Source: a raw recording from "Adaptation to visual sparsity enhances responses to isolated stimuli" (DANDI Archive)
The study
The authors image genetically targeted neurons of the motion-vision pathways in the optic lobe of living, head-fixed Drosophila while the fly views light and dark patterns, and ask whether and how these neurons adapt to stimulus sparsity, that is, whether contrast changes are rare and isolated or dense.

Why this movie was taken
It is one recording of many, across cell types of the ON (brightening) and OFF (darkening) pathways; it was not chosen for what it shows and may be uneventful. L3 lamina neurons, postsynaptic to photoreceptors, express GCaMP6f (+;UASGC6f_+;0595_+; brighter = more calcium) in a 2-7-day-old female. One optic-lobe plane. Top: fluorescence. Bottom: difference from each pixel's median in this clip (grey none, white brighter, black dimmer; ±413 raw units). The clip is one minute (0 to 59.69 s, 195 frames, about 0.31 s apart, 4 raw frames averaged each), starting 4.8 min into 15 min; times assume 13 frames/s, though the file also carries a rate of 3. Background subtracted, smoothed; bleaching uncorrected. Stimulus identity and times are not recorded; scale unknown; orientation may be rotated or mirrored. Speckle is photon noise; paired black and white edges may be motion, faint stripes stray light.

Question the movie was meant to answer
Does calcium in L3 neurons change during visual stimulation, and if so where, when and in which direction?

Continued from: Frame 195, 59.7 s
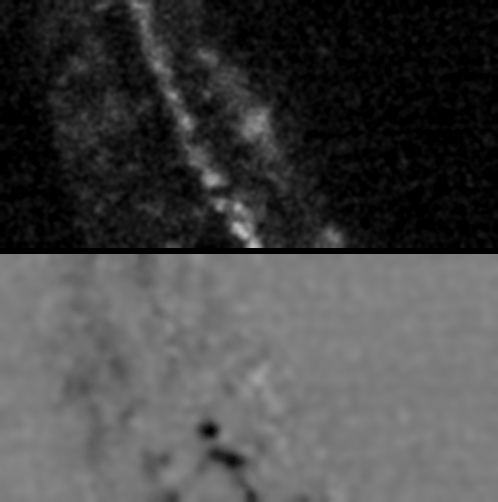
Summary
L3 lamina neurons receive histamine from photoreceptors. Other work shows that light hyperpolarizes them and lowers calcium in their medulla terminals, while darkness raises it, with a sustained signal that tracks luminance (PMC8967382). Here the beaded row, probably L3 terminals in M3, shows changes on two time scales. Calcium starts low along the row (the most variable beads about 40% below median until 7.1 s), steps up by 7.7 s and stays higher, those beads averaging about 20% above median to 28.3 s. It drops back to the opening low at 38.5–40.0 s and afterwards hovers near or below median. On top of this, brief rises lasting a second or so peak near 9.5, 11.1–11.7, 12.3–12.6, 14.5, 16.3, 18.2, 20.0, 21.5, 25.2, 28.0, 31.1–31.7, 32.9, 33.8, 36.0, 37.5, 56.3 and 57.8 s. Shorter lows along most of the row come at 28.9, 36.6–36.9, 43.1, 47.7, 57.2 and 58.8 s. Alternating release from and return of histaminergic inhibition could drive these swings.

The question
Yes for the change, no for its cause. L3 terminal calcium probably moves in both directions, mostly along the whole row at once. The bead columns change most in absolute brightness, partly because they are brighter; relative to their own medians the strongest of them swing about one and a half to two times as much as the middle. Three findings favour calcium over movement. The shared change has one sign across nearly all labelled structures, while the parallel band hardly follows. Falls after 16.3, 25.2 and 56.3 s remove about a third to a little over half of the excess above the opening low in 0.3 s, not far from the speed at which calcium falls in another L3 recording from this study, where row-wide swings are regular. And the faint territory and small processes turn slightly earlier than the row, whereas a rigid focal shift should move all of them together. Small sideways shifts occur but scarcely alter the measured signal; axial movement cannot be excluded, notably at 7.4 and 36.6 s. Without stimulus times, the movie cannot show that patterns caused any swing, which polarity did so, or whether L3 adapts to sparsity.

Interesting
1. The long lows at 0–7.1 and 38.5–40.0 s reach the same level, and the small processes nearly vanish in both. A steady bright screen between stimulus blocks could hold L3 hyperpolarized in this way; a held change of focus is the rival. Confidence is moderate that calcium is low, low that light is the reason. The stimulus log, or a calcium-insensitive red marker in L3, would decide.

2. Neighbouring columns separate between 49.5 and 56.0 s: the beads average about 15% below median while the far end averages about 10% above, with far-end peaks at 51.4 and 54.5 s. Locally brighter light over the bead columns could do this, as could tilting tissue. Confidence is moderate. Receptive-field mapping of each terminal would test it.

3. The faint territory and small processes follow the row with the same sign but lead it by very roughly 0.05–0.1 s, and their signal fades sooner. They could be parts of L3 with faster calcium handling, or other labelled cells sharing its drive. Confidence is moderate for the lead, low for the identity. Faster imaging, an L3-specific split line and a z-stack would test it.

